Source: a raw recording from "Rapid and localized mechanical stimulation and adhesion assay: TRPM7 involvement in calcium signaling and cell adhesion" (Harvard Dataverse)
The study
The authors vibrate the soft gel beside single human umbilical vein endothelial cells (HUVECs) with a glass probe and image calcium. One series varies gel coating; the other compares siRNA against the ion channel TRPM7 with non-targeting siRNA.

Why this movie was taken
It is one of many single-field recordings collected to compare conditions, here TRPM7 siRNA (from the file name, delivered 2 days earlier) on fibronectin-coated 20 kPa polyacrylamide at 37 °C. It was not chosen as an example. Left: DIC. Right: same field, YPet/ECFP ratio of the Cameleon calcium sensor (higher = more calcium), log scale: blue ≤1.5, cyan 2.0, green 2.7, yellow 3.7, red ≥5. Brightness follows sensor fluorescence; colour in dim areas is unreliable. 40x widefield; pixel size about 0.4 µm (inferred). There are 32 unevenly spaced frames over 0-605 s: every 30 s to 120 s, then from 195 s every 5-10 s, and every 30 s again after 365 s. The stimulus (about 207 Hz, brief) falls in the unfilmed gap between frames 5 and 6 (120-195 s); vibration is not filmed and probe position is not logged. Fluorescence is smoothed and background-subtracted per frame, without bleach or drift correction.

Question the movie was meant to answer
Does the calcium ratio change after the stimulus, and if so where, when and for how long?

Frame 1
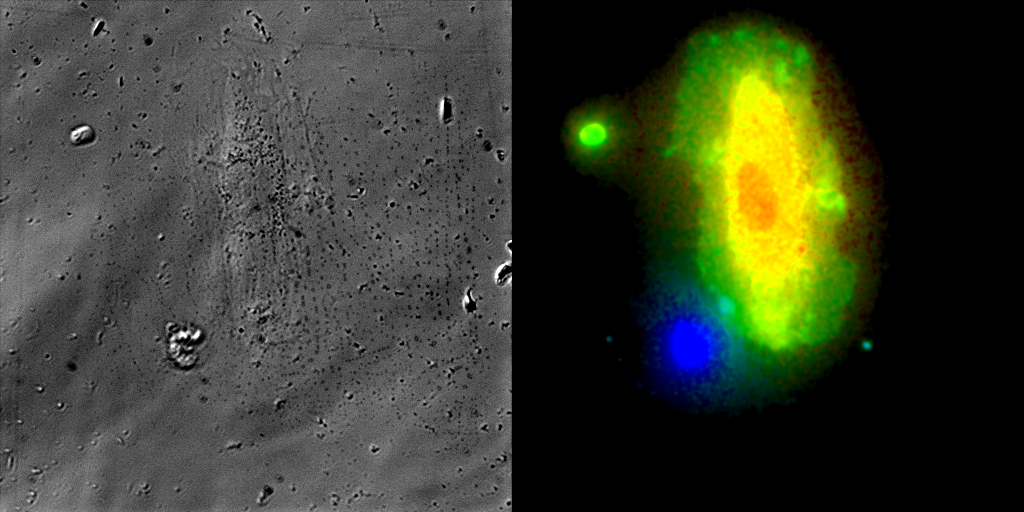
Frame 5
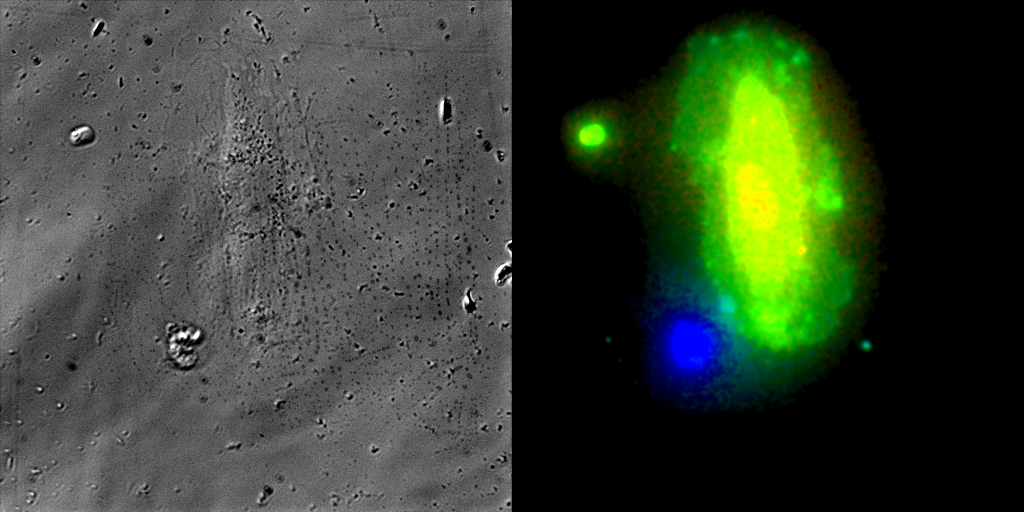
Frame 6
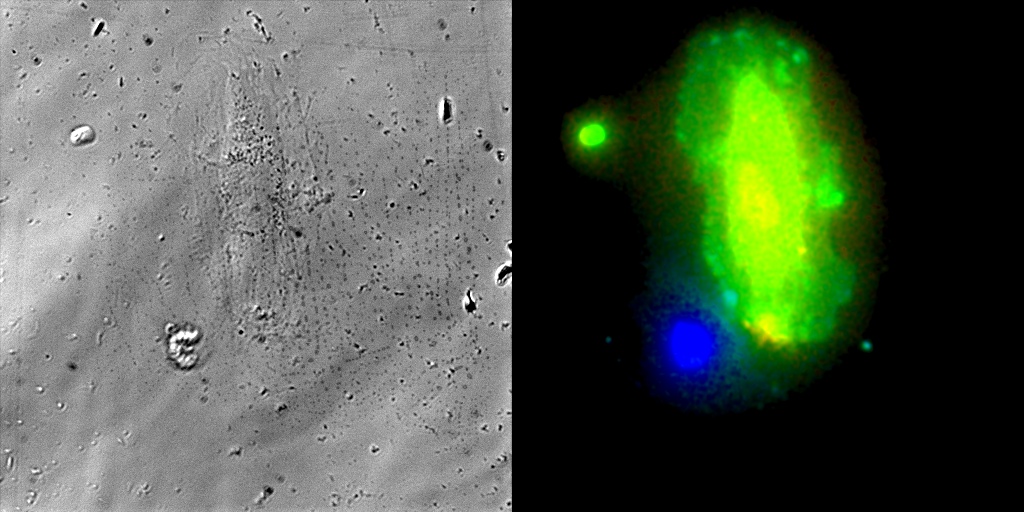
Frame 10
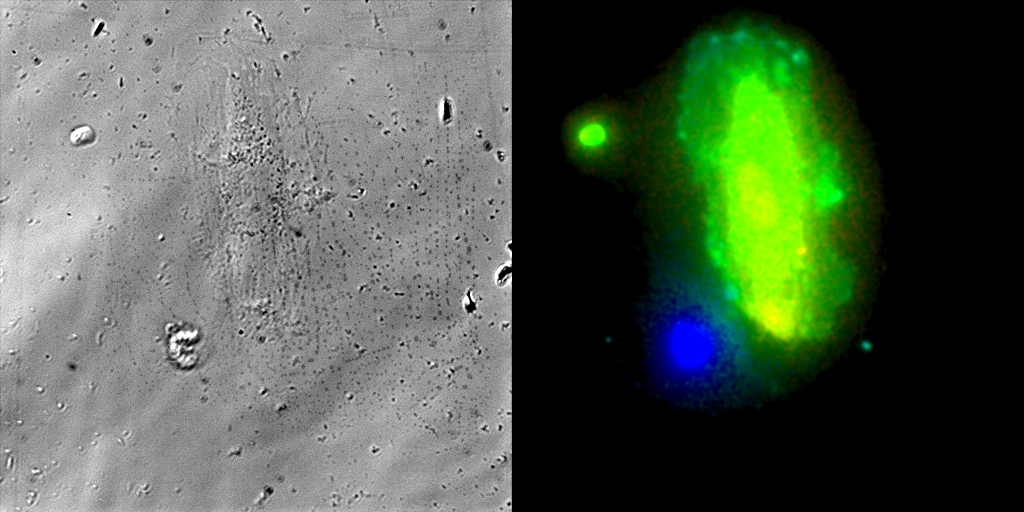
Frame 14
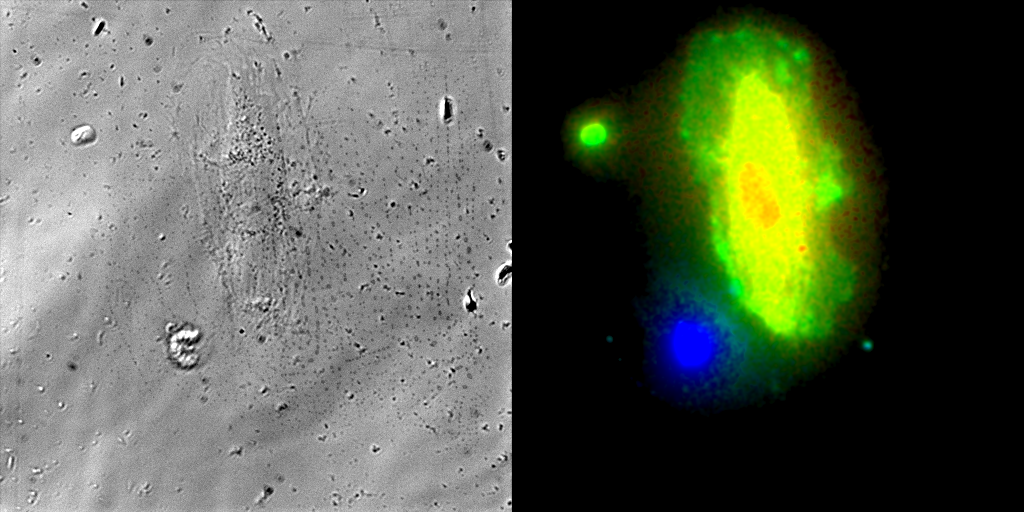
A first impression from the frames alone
Local calcium rise at one end while the rest of the cell keeps falling, with no propagation. Seen: between the last pre-stimulus view and the first view after the gap (120 to 195 s by schedule), the tip changes from the lowest part of the thick cell to the highest. It starts as a ragged strip at the very edge, then becomes a rounder patch reaching roughly 25 µm inward, and fades by about 235 s. Over the same views the body and probable nucleus keep falling. Using the values in the notes, the tip goes from about 0.88 of the body (3.0/3.4) to slightly above it, so the change relative to the cell's own trend is larger than the raw rise suggests. Field-wide bleaching or drift cannot raise one end and lower the other. Inference: entry near the probable probe site is buffered before it triggers ER release. A small membrane wound that reseals, or release from stores confined to the tip, would look similar. This may be a sub-threshold response that a whole-cell average would score as none.

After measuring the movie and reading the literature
Local calcium rise at one cell end
After the gel beside this blood-vessel cell was briefly shaken, calcium was raised at one end for about a minute while the rest of the cell kept drifting down, a local response that the authors' group had already described.

Not testable here: probe position, calcium source, wounding and raw channels. What follows is one cell and one stimulus, compared with five other movies.

The observation is real. Calcium in this HUVEC was already drifting down. In the first frame after the stimulus gap the end near the debris had risen while the nucleus and far half had fallen further. Tip/body ratio, tracked at the moving edge, was 0.856 +/- 0.008 in five baseline frames, 1.03 at 195 s, 1.13 at 215 s and 0.99 at 235 s, settling near 0.91.

Processing could have changed the edge but not made the patch. Simulated channel shifts, background errors and retraction change the tip by at most 0.034 log units; the real change reaches 0.25. A constant fluorescent speck excludes a field-wide change.

'No propagation' needs narrowing. The half-height front moves about 16 um inward in 40 s and slows. What is absent is a wave through the whole cell. At 225-235 s the body and far end turn upward together, least beside the patch.

Several measurements speak against a strong claim. The near third of the cell rises only 5% over the last baseline frame and is below the baseline mean, so the group's earlier 10% rule would score it as no response. Implied YPet and ECFP move oppositely from 195 to 215 s but rise together across the gap, and both fall at the edge. The tip retracts about 5 um and its rim dims as the patch appears, so a resealing wound is not excluded.

End-focused rises appear in 2 of 5 other movies, one TRPM7 siRNA and one non-targeting; one is global, one shifts uniformly and one shows nothing. These counts say nothing about siRNA.

The event is known. The source paper calls a transient near the probe with weaker distant response its typical result and scores a 50-pixel region beside the probe, so whole-cell averaging is not its method. The nearest paper, PMC3203865, gives local responses in 20% of control cells, loss of most responses in EGTA, and mainly local ones with stores or PLC blocked. Local entry without wider release is therefore the best reading (a weak local response to the vibration is about 78% likely), but the mechanism is borrowed from print, not seen. 'Sub-threshold' is untested.

What remains is a detail of scoring: on a falling baseline, an ROI on the patch gives 0.08 against the basal mean but 0.16 against the last baseline frame, and a late whole-cell rise can supply the maximum. How the authors scored this cell is unknown.

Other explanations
1. Small membrane wound that reseals: about 12%. For: edge onset, tip retraction, loss of tip-edge brightness 0.822 to 0.443, which could be retraction or lost sensor. Against: brightness just beside it did not drop (0.638 to 0.670 at 255 s); in osteoblasts deformation gave local and micro-injury global rises (PMC4168753). Not excluded.
2. Release from stores confined to the tip: about 5% as sole source; not separable here. Print favours entry (EGTA).
3. Optical or processing artefact: about 3%. Simulated shifts, background errors and retraction change the tip by at most 0.034 log against a real 0.25. A pH change or a calcium-independent sensor effect cannot be tested.
4. Local event unrelated to the stimulus: about 2%. None in 5 baseline frames, but these are 30 s apart and the stimulus gap is 75 s.

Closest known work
PMC3203865 (opened), the nearest: same group, HUVECs on gel, same sensor; names global (80%) and local (20%) responses in controls, the latter with little or no distal rise, and tests entry and stores. Differs: horizontal vibration near 140 Hz with the probe in the gel, no siRNA. Left over here: only the detail of a local patch on a falling baseline, in one cell.
PMC4422584 (opened): source; same assay, local response called typical.
PMC4168753 (opened, passages): AFM on osteoblasts; local rise with deformation, global with micro-injury; recovery about 2 s.
PMC8429465 (opening seen in search only): TRPM7 agonist calcium entry at membrane microdomains; no local vibration.

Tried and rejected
Misregistration, background error and edge retraction as the cause: simulated, too small or of the wrong sign for the tip median. Probe localisation from DIC: field shift is near zero, upper cell moves up to about 1 px, and two windows below the tip give 3.5 and 5.8 px, possibly rearranged particles; suggestive only. Late rise as a wave from the patch: rejected, simultaneous at the far end and weakest beside the patch. Effect of siRNA: not testable with 4 and 2 cells. Recovery of raw channels from display brightness: mixed result, and the encoding is assumed.

